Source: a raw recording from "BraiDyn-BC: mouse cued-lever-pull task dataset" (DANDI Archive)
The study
A shared collection pairing wide-field calcium imaging of dorsal cortex with behaviour while 25 water-restricted, head-fixed mice learn over 15 sessions to pull a lever with the right forelimb within 1 s of a tone and hold it for water. Mice were also imaged at rest and, under anaesthesia, during sensory stimulation.

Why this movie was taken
One of many sessions, collected to relate cortex-wide activity to movement and learning; this excerpt was not chosen for its content. Awake female VGluT1-Cre::Ai162 mouse, 203 days old, training day 9 (49 of 63 trials rewarded). GCaMP6s in excitatory neurons reports population calcium, not single cells, through intact skull. Left panel: blue-excited fluorescence. Right: blue minus violet dF/F against each pixel's 25th percentile in this clip, -6.0% (black) to +24.3% (white); some blood-flow signal remains on vessels. Olfactory bulbs top, visual cortex bottom, left hemisphere left. Clip 0-59.4 s, 199 frames about 0.3 s apart, each averaging 9 raw frames; scale not recorded. Tones (0.2 s, followed by successful pulls): 3.9, 30.0 s. Water: 4.5, 30.1 s. Longest lever-pulling bouts: 4.5-12.5, 16.6-20.8, 30.0-36.3 s, with licking in each; shorter bouts of both occur in between and until the end.

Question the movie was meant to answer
Where and when does dorsal cortical activity change, if at all, around tones, pulls, licking, water and other movement?

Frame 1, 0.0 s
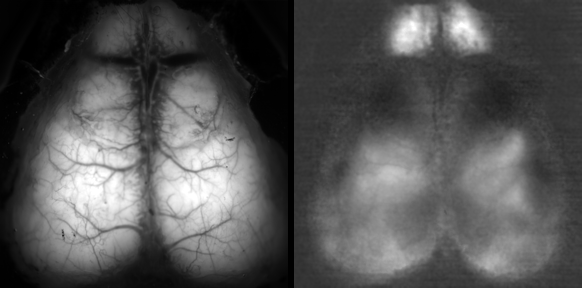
Two mirror-image hemispheres of dorsal cortex lie behind the olfactory bulbs, with frontal motor areas in front, somatosensory areas in the middle and lateral parts, retrosplenial cortex along the midline and visual cortex at the back. Excitatory neurons throughout carry GCaMP6s. When they fire, calcium enters and the reporter brightens, so each patch sums many cell bodies and their processes, and the slow sensor outlasts the spikes. Surface vessels supply this tissue and absorb light, so some haemodynamic signal may persist on them. In other work on mice, forelimb and orofacial movements engage sensorimotor cortex, often on both sides and along with wider areas. The trained mouse will soon hear a tone, pull and lick for water, testing which regions change and when.

Nearly 4 s before the first tone, the cortex is already unevenly active. Calcium is highest in both bulbs, probably reflecting sniffing or odour input, although breathing is not measured here. It is moderately raised in both central, probably somatosensory-parietal, regions and along the posterior visual margin, whereas the anterolateral frontal cortex, probably including motor areas, sits below its clip baseline. This roughly bilateral pattern fits spontaneous activity, arousal or uncued movement, or the slow decay of an earlier event; one frame cannot separate them.

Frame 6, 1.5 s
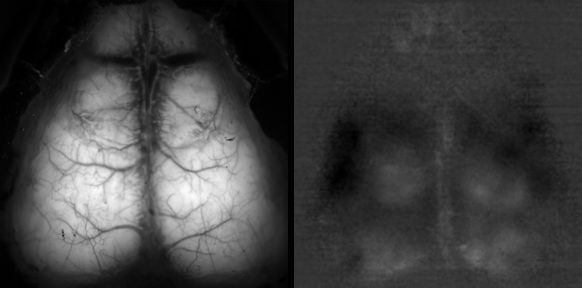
The cortex is settling out of an earlier active state, with the first tone still more than 2 s away. Calcium in the central somatosensory-parietal and posterior visual areas of both hemispheres falls steadily over about 1.5 s, leaving only faint patches. This favours the earlier suggestion of a decaying event: excitatory neurons probably fire less, and calcium clearance and slow GCaMP6s unbinding stretch out the decline.

The olfactory bulbs follow a different course. They dim gradually until 1.2 s, then drop almost to baseline within one 0.3 s frame. Reduced sniff-driven input could contribute, but so abrupt a loss is quick for this sensor, so movement or blood-signal correction may add to it.

From 1.2 s, lateral, probably face-related somatosensory cortex dips below its clip baseline, most strongly on the left. This may be a lull in firing or residual haemodynamics. The midline vessels' brief brightening at 0.3 s is more likely vascular or motion-related than neuronal.

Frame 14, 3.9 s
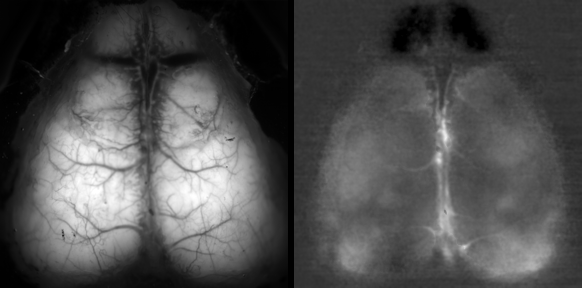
Posterior and lateral cortex re-engage before the tone, so this rise cannot be a tone response. The central somatosensory-parietal patches finish decaying by about 2.4 s. Visual cortex then becomes asymmetric: calcium builds on the right from 2.4 to 3.0 s while the left stays below its clip baseline, and the left joins by 3.6 s. In lateral, probably face-related, somatosensory cortex the right side, which dipped less, returns to baseline first and stays there; the left then overtakes it, reaching about 4% by 3.6 s. Frontal cortex rises weakly. The load sensor averages only 0.2 of its session mean from 2 to 4 s, and no pull or lick is registered, so large body movement is unlikely. Whisking, a change in arousal or anticipation of the tone remain possible.

Both olfactory bulbs fall well below baseline between 1.8 and 2.4 s and stay there, perhaps because sniff-driven input weakens in the still animal, with blood signal contributing.

At 3.9 s, in the frame that averages over the tone, average cortical calcium about doubles, most clearly in the right forelimb area, so a first tone or preparation effect may be mixed in. The midline vessels and their branches brighten far more. That vessel-shaped jump occurs without a sideways shift of the brain, so displaced blood or imperfect blood correction is likelier than sliding motion.

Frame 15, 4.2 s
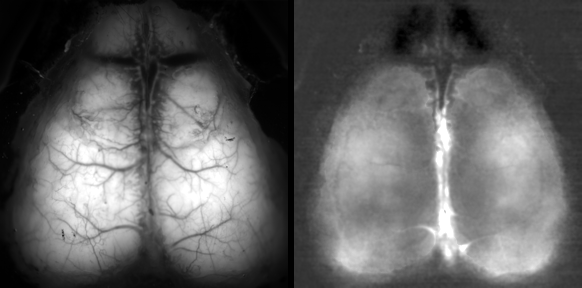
Soon after the tone, excitatory activity climbs across both hemispheres, much faster than in the pre-tone build-up. Over two 0.3 s frames calcium rises most in the forelimb and lateral, probably face-related, somatosensory cortex, by about 9 to 17%, and by about 10% in the hindlimb and trunk territory and the posterior visual margin. Frontal cortex and the medial cortex around the retrosplenial area rise less, by about 6% each.

Water has not yet come, so reward cannot drive this, and the first registered pull (4.5 s) and lick (4.7 s) have not come either. The timing fits the cue triggering pull preparation, postural bracing or arousal, but the rise began before the tone, and 0.3 s frames cannot separate hearing from movement too early to reach the lever. Its near-symmetry, despite a right-forelimb task, suggests more than a left-hemisphere limb command, perhaps whisking, facial or whole-body movement.

The midline vessels brighten further, so the earlier jump was no single-frame flicker. Its vessel shape, with no sideways shift of the brain, still suggests displaced blood or imperfect blood correction. The olfactory bulbs stay below baseline, though less deeply.

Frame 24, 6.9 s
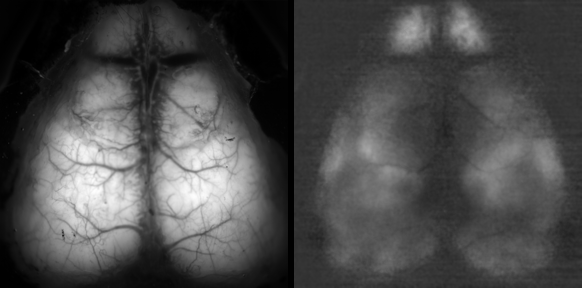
Sensorimotor cortex fires in a strong, brief burst around pull and reward onset, then quietens while pulling and licking continue. By 4.8 s, calcium peaks in lateral and anterior somatosensory cortex of both hemispheres, probably face and forelimb areas, and spreads into frontal motor and posterior visual cortex. The right patch shrinks first, while the left lateral focus stays intense at 5.1 s. Most areas then fade until 6.6 s, at a pace consistent with less firing plus slow GCaMP6s decay. So the burst fits movement initiation, first licks or arousal better than sustained lever holding, though water at 4.5 s comes too close to separate these causes. Weaker central and lateral foci persist, perhaps from continuing limb and mouth feedback.

The olfactory bulbs recover and brighten clearly by 5.4 s, then keep rising as cortex falls. Renewed sniffing is possible, with blood signal contributing.

The midline vessel brightening is gone by 4.8 s, supporting a transient motion or correction effect.

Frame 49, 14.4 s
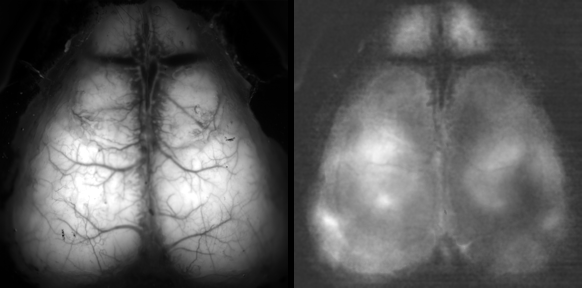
Activity first narrows to somatosensory cortex, then spreads widely in two peaks and becomes stronger on the left. While pulling and licking continue, visual cortex falls below its clip baseline by about 9 s, but paired central, probably limb and trunk, territories stay active at about 8%. Their anterior, probably forelimb, foci strengthen from about 10.5 s. The earlier quietening was therefore only partial, and movement feedback or renewed movement may sustain this input.

The right forelimb focus leads at 11.7-12.0 s, but the left overtakes it by 12.3 s, just before the long pull ends at 12.5 s, and frontal, medial and visual cortex join by 12.9 s. Because the left hemisphere chiefly serves the pulling limb, a change of grip or release of the lever is possible, though the limb is not visible. After a dip near 13.5 s, a second peak comes at 14.1-14.4 s. Left posterior parietal and posterolateral, possibly auditory, foci are then strong, the latter near 20% with a weaker right counterpart. The mouse is not at rest: licking continues throughout, and a brief pull follows at 14.5 s. No tone occurs here, so self-made sound or whisking could contribute.

The bulbs dim, then recover fully by 13.8 s, and the midline vessel signal returns weakly, probably from blood.

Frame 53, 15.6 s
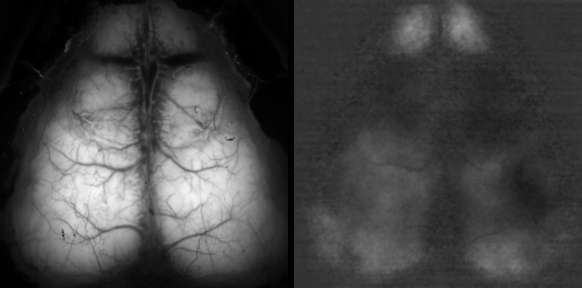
The burst collapses across almost the whole dorsal cortex once the mouse stops licking and makes its last short pull, both ending at 14.7 s. The left forelimb-related, posterior parietal and possibly auditory foci weaken together, modestly at first and then steeply after 15.0 s, leaving only faint signal by 15.6 s, before the next bout begins at 16.6 s. Excitatory firing has probably dropped in all of them, with calcium clearance and slow GCaMP6s decay shaping the fall. Such a shared ending, within a second of the last movement, fits a movement or arousal episode better than separate sensory events.

Frontal motor cortex sinks slightly below its clip baseline, as does a right lateral, probably whisker-related, patch already dark at 14.7 s. Reduced firing or delayed, incompletely corrected blood flow could explain both.

Right posteromedial visual cortex instead doubles to nearly 8% at 15.0 s and is still about 6% at 15.6 s, while the left fades from 10 to 5%. The olfactory bulbs stay active. This regional difference argues against a uniform loss of light. The weak midline vessel signal largely vanishes by 14.7 s, before most of the cortical decline.

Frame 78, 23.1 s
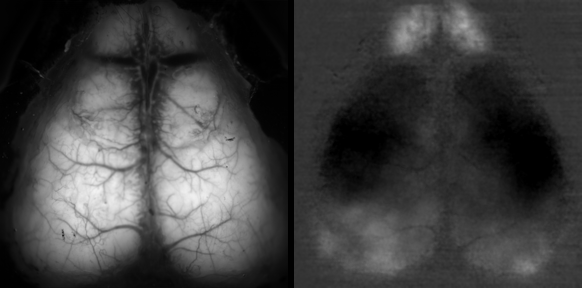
Uncued pulling and licking re-engage sensorimotor cortex without a tone or water. Just after the bout starts at 16.6 s, frontal and somatosensory cortex rise on both sides while visual cortex falls. The left, probably forelimb, focus leads until about 18.0 s; a right counterpart and lateral, probably mouth-related, foci stand out by 19.2 s. Limb, trunk and mouth territories are still active at 20.7 s, so ongoing movement can sustain this pattern, though more weakly than the cued burst. The right forelimb focus is strongest, about 14%, at 21.0 s, just as pulling and licking end, perhaps with a change of posture.

The pattern then reverses. By 21.9 s sensorimotor activity has faded, while visual and posterolateral cortex, more on the left, and paired medial frontal patches rise. They peak at 22.2 s, during a brief pull (22.0-22.2 s) that lifts most areas a little but does not restore the full sensorimotor pattern. By 23.1 s lateral frontal and somatosensory cortex lies far below its clip baseline on both sides, yet visual cortex stays active. The load sensor averages only 0.2 of its session mean from 22 to 24 s, so reduced firing in a nearly still mouse is likely; delayed blood inflow, incompletely corrected, may deepen the trough.

The bulbs dim at pull onset, recover, peak near 19% at 22.2 s and halve by 23.1 s, perhaps with changing sniffing.

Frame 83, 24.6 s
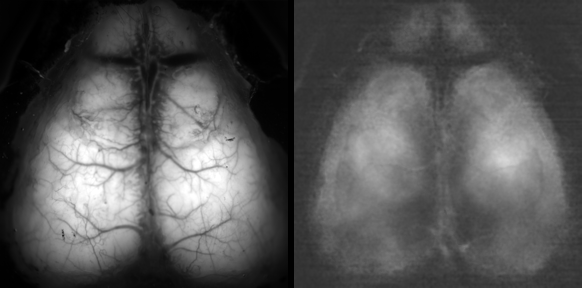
The cortex switches from its quiet, visually dominated state to a widespread sensorimotor one as an uncued bout of licking and pulling begins. Until 24.0 s the frontal and somatosensory trough only partly fills in, while visual cortex and the bulbs stay active. Then, within one 0.3 s frame, frontal and somatosensory cortex jump above baseline on both sides as licking starts at 24.3 s. By 24.6 s, around the pull that begins at 24.7 s, calcium concentrates in paired central, probably limb-related, somatosensory areas, strongest on the right, with frontal and lateral cortex also raised. Medial parietal and retrosplenial cortex lag, and visual cortex does not share the surge.

No tone or water is needed, and the activation starts with the licks rather than waiting for the lever. The right-sided lead argues against a purely right-forelimb signal and suggests that posture or the other limbs contribute. The midline vessels flash at 24.3 s, much as around the first tone, so blood signal may inflate the initial jump; the later foci, not vessel-shaped, are better evidence of firing. The bulbs dim again, as at the previous pull onset.

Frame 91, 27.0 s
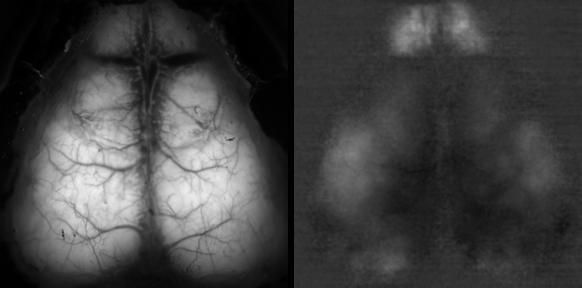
The uncued pulling bout drives sensorimotor cortex, which then retreats from front to back as the pull ends. The right, probably forelimb, focus is strongest at 24.9 s, near 20%, after the midline vessel flash has faded, which supports real firing. As it falls, the left forelimb focus keeps rising to about 16% at 25.8 s and dominates by 26.1 s, so the hemisphere serving the pulling limb outlasts the other. Frontal motor cortex fades first and is within about 2% of baseline by 26.1 s, while the somatosensory foci persist. The recorded pull ends at 26.3 s, so limb feedback or slow GCaMP6s decay could outlast the motor signal.

By 26.7 s frontal cortex lies at or below its clip baseline, a weak oblique somatosensory band remains on the right, and broader activity remains on the left. By 27.0 s the central foci have gone and paired lateral patches, probably whisker-related, stand out, stronger on the left. They change little while their surroundings fall, in territory that was active during the burst, so they may be partly residue as well as whisking, which is not visible here.

The bulbs climb as cortex falls, peak at 26.4 s as the pull ends, then dim, again suggesting sniffing. Posteromedial visual patches rise and fall similarly.

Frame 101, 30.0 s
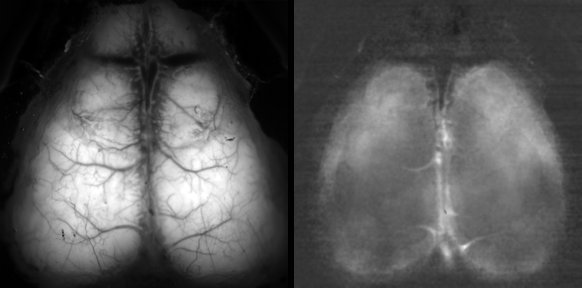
The cortex sinks into a quiet state, then re-engages almost everywhere just before the second tone. The lateral, probably whisker-related patches and the bulb signal are gone by 27.6 s, and most somatosensory, parietal and visual cortex drops below its clip baseline. Firing has probably fallen in a nearly still mouse (load 0.3 of its session mean from 28 to 30 s), although delayed blood signal may deepen the trough. Paired medial frontal, probably secondary motor, patches stand out at 27.9-28.5 s, then weaken as visual foci rise, first on the left and on both sides by 29.1 s. Medial frontal activity could reflect waiting or preparation, but it fades before the pull.

There is no widespread build-up at 29.4 s, but by 29.7 s, in the frame before the tone, nearly all cortex has jumped. Medial frontal and retrosplenial cortex lead at about 6%, anterolateral frontal cortex reaches 4%, and the limb areas lag. By 30.0 s frontal motor and anterolateral, probably forelimb and face, cortex rises most, again on both sides. The jump therefore starts too early to be a response to the tone. Water comes only 0.1 s after the tone, and licks register from 30.0 s, so the mouse was probably already moving. The returning midline vessel flash means that blood signal may inflate the uniform part of the jump.

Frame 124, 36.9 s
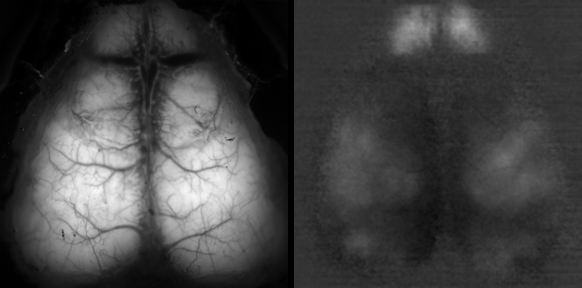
Sensorimotor cortex fires in two waves on a raised background during this pull-and-lick bout. By 31.2 s the midline vessel flash has gone, yet frontal, lateral (probably face-related) and paired central (probably limb and trunk) areas remain active, supporting real firing. Visual cortex is strong on both sides at 30.9-31.2 s, then falls to near baseline by about 32 s while the somatosensory foci stay at 6-9%.

A second, near-global rise follows by 33.6 s without a new tone or water, in the two seconds when the load sensor is highest in the whole clip. The left central focus is prominent first, then a right, probably forelimb, focus dominates at 34.5 s near 21%. Renewed body movement is therefore a likely drive; the switch of sides suggests the left limb or posture also contributes. The broad signal fades by 35.7 s, as licking stops and before the pull ends at 36.3 s, leaving limb and posterolateral activity; the right forelimb focus recovers to about 13% as the pull ends. By 36.9 s frontal and medial cortex is at or below its clip baseline, with weak somatosensory residue.

The bulbs brighten after water, as in the first trial, then surge twice to about 20%, at 33.0 and 35.1 s, falling to about 7% between them as the second cortical wave begins. Changing sniffing could explain this.

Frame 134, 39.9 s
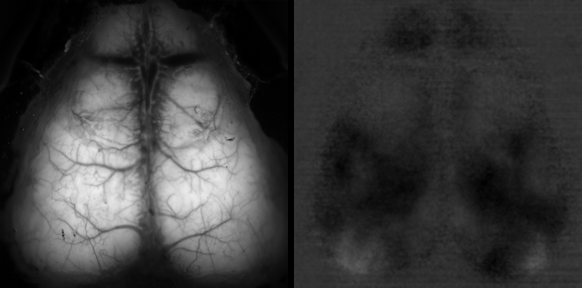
Limb and trunk areas lead a brief activation, which accompanies an uncued pull, between two near-global troughs. After the long pull, most cortex falls below its clip baseline by 37.5 s, but paired medial somatosensory foci, probably hindlimb and trunk, stand out. Frontal and lateral cortex join by 37.8 s, as a pull (37.7-38.5 s) and brief licking begin, and by 38.4 s somatosensory, frontal and visual areas are active on both sides, while medial cortex lags. The early medial foci suggest a postural adjustment just before the pull.

The activity retreats to the central foci by 39.0 s, half a second after the pull ends, then nearly all cortex plunges within one 0.3 s frame. That is abrupt for GCaMP6s, so imperfect blood correction probably adds to reduced firing.

By 39.9 s frontal and medial cortex is back near baseline, somatosensory cortex stays low and paired posterolateral visual foci emerge, resembling the earlier post-movement state. The bulbs brighten to about 7% as the pull ends, then fall below baseline, unlike in that earlier state, so their activity is not tied to visual cortex's.

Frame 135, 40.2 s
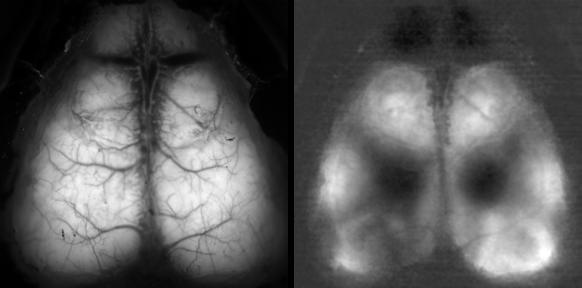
Excitatory neurons across much of the cortex fire together within one 0.3 s frame, in a pattern that differs from the earlier movement bursts. Medial frontal motor areas and the lateral, probably face-related or auditory, margins jump to about 15%, and visual cortex rises too, whereas the paired central, probably limb and trunk, territories stay dark. No tone, water, pull or lick is registered at this moment, so whisking, arousal or a spontaneous synchronous event fits better than a limb movement, though nothing here shows which.

Visual cortex responds much more strongly on the right, about 17% against 8%. Its posterolateral focus, already emerging at 39.9 s, becomes the brightest spot, and a rim of activity surrounds a weaker centre, perhaps several visual areas active together. The left focus brightens too, but spreads less.

GCaMP6s can rise this fast when many cells fire at once. The spared centres, the olfactory bulbs still below baseline and the absence of a midline vessel flash argue against a uniform artefact, although blood signal may deepen the dark centres.

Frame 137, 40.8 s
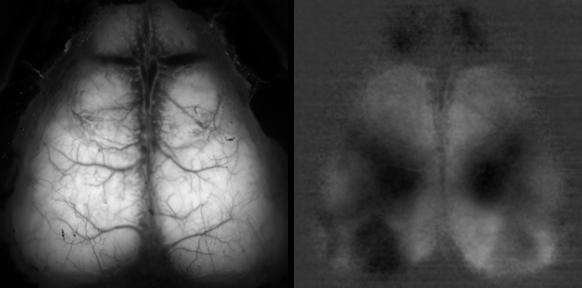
The synchronous event largely ends within about 0.6 s, but not at the same rate everywhere. The lateral margins and left visual cortex lose about 40% by 40.5 s and reach or fall below baseline by 40.8 s. Right visual cortex and medial frontal cortex hold on through 40.5 s, then drop steeply, and medial frontal and retrosplenial cortex still keep about 5-7% at 40.8 s. Firing has probably stopped laterally. The frontal fall is no faster than GCaMP6s decay, with half-times of about 0.4-0.65 s measured in other transgenic mice [PMC4177405], whereas the lateral collapse is quicker, so blood inflow or its imperfect correction may add to it. A brief event without sustained sensorimotor activity, pull or lick fits a whisk, an arousal shift or a spontaneous event.

Visual cortex separates into parts as it fades. An oval on the left, probably primary visual cortex, drops below its clip baseline. The matching right centre dims, while its medial and lateral borders, probably higher visual areas, stay raised. This strengthens the idea that the rim comprises separate areas.

The paired central limb and trunk troughs persist and extend anterolaterally, toward forelimb or face territory. Reduced firing or delayed blood signal could deepen them. The bulbs stay low.

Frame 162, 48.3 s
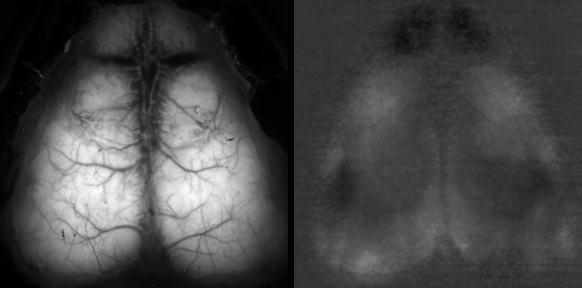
The cortex cycles through two activations with uncued pulls, each followed by a retreat. Licking starts at 41.0 s and a pull at 41.1 s, and by 42.0 s the dark central limb and trunk territories have become active on both sides, with lateral frontal and face-related cortex. The 40.2 s event therefore came just under a second before movement and may have led into it.

The forelimb foci peak at 42.6 s as the pull ends. By 43.2 s frontal and medial cortex is below its clip baseline, leaving lateral, probably mouth-related, foci and a right-biased central focus, perhaps from limb feedback. At 44.1-44.7 s small paired medial, probably hindlimb or trunk, foci stand out while the midline vessels brighten. A broad rise follows, peaking at 45.0-45.3 s, right-stronger in frontal cortex, as licking and a pull begin at 45.0 s; by 45.9 s it is already fading. This resembles the 37.5-38.4 s sequence, with medial body areas again leading, perhaps through posture, though blood signal may contribute.

Nearly all cortex is in a trough by 47.1 s, when the load sensor shows an almost still mouse. Retrosplenial cortex recovers first, reaching about 6% at 48.0 s while limb areas remain dark, and lateral frontal and left visual cortex join at 48.3 s as the next pull begins. The bulbs brighten late in each bout, at 42.6 and 46.2 s, and dim in between.

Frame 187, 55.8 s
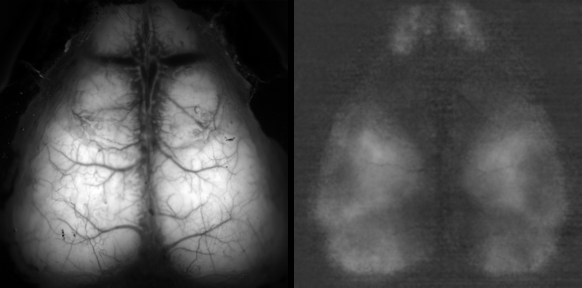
The cortex keeps cycling between widespread sensorimotor activation and retreat without tone or water, and each activation goes with a recorded pull. Frontal, somatosensory and visual cortex are active on both sides, peaking at 49.2 s during a pull with licking (48.2-49.5 s). By 50.7 s sensorimotor cortex lies far below its clip baseline while visual cortex stays raised, more on the right, much as at 23.1 s; the load sensor shows near-stillness, so reduced firing is likely, with delayed blood signal deepening it.

Medial frontal and retrosplenial cortex rise next, by 51.3-51.6 s, around still-dark limb territories, just before a short pull and lick at 51.8 s. Anterolateral frontal and forelimb cortex follow, peaking at 52.5-52.8 s, with the left forelimb focus strongest at about 15% and visual cortex weak. The activity shrinks by 53.4 s to lateral somatosensory foci.

The order repeats. At 54.6 s paired medial frontal, probably secondary motor, patches and lateral, possibly whisker, foci surround dark central limb and trunk territories, and these territories are active by 54.9-55.2 s as a pull begins at 54.9 s. With the similar reversal at 40.2-42.0 s, this suggests frontal preparation before movement feedback, though recovery from the preceding trough could also explain it. By 55.8 s frontal cortex has quietened.

The bulbs brighten after every pull, near 49.8, 53.1 and 55.8 s, having been dim at its onset, so they follow movement with a delay, perhaps through sniffing.

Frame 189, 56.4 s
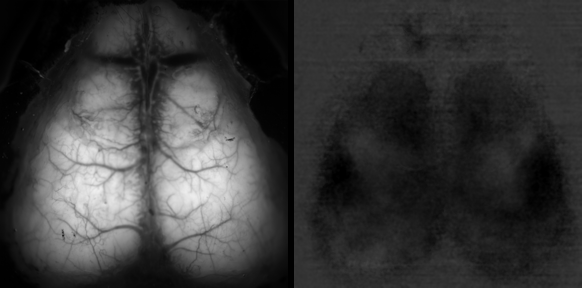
Excitatory activity collapses across the whole dorsal cortex within about 0.6 s, soon after the pull ended at 55.5 s, starting at the front, midline and lateral margins. By 56.1 s frontal, retrosplenial and lateral, probably whisker-related, cortex has slipped below its clip baseline, visual cortex has faded and hindlimb and trunk areas are near baseline, while the paired, probably forelimb, foci shrink but persist at about 4%. By 56.4 s these too are only faint relative highs inside a near-global trough. Outlasting the frontal signal again fits limb feedback or slow GCaMP6s decay after a brief movement, as at 24.9-26.7 s.

The lateral patches become the deepest part of the trough on both sides, having already been weaker than their neighbours at 55.8 s. A lull in whisker input is possible, but so broad and steep a fall outpaces the sensor's usual decay, so blood inflow or imperfect correction probably deepens it.

The olfactory bulbs lose their modest signal more gradually, from about 4% at 55.8 s to 3% at 56.1 s and just below baseline at 56.4 s, a pace the sensor can follow if sniff-driven input is weakening.

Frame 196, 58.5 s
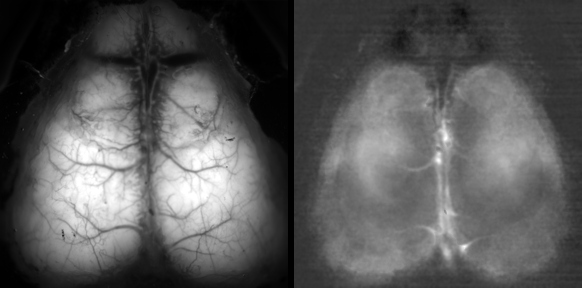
The cortex passes through a quiet state led by midline and frontal areas, then switches almost everywhere into activation as licking resumes. At 56.7 s the trough is near-global, but by 57.0 s retrosplenial cortex rises modestly on both sides. By 57.3 s anterolateral frontal, probably orofacial motor, patches join at 4-6%, while somatosensory limb cortex stays dark. This could be preparation for movement. In other mice pulling a lever without a cue, cortex-wide activity predicted pulls seconds ahead, although average motor and limb signals fell before rewarded pulls [PMC9671502]. Here the frontal patches are already weakening by 57.6 s and nearly gone by 57.9 s, as paired, probably primary visual, ovals sink further.

Within the next frame, frontal and lateral cortex jump above baseline as licking starts at 58.3 s, and by 58.5 s paired central, probably limb-related, foci dominate, while medial parietal cortex lags. No pull is registered yet, so mouth movement, posture or a forming limb movement could drive this. The midline vessels flash again and stay bright, so blood signal may inflate the uniform rise, though not readily the separate foci.

The bulbs darken through 57.9 s and partly recover with the surge, perhaps reflecting changing sniffing.

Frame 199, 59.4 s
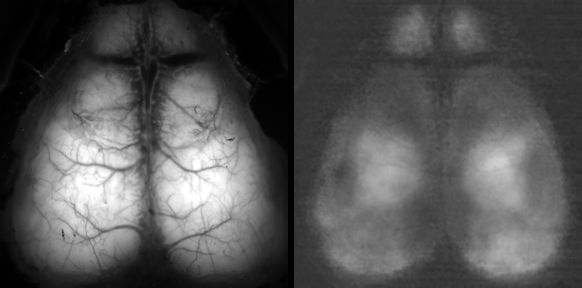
The uncued activation peaks around a brief lever pull and narrows to somatosensory cortex, again retreating from the front. By 58.8 s the midline vessel flash has vanished while the paired central, probably limb-related, areas and visual cortex have brightened further, supporting real excitatory firing; anterolateral frontal cortex only holds its level. A pull registers at 59.0 s, so this activity was building before the lever moved, with licking under way. The central foci extend backward, probably into hindlimb, trunk or parietal territory, with the right strongest at about 19%. By 59.4 s frontal motor cortex has fallen to about 3%, yet these foci persist and visual cortex stays raised, more on the right, where it is still rising. As at 24.9-26.7 s, this order fits a brief movement outlasted by limb feedback or slow GCaMP6s decay.

The left lateral, probably whisker-related, patch darkens from 59.1 s, so the body-related activity is not simply spread across all somatosensory cortex.

The bulbs darken slightly further at 58.8 s, then jump above baseline within one frame and keep brightening, as after earlier pulls. Renewed sniffing could drive this, though blood correction may exaggerate the jump.

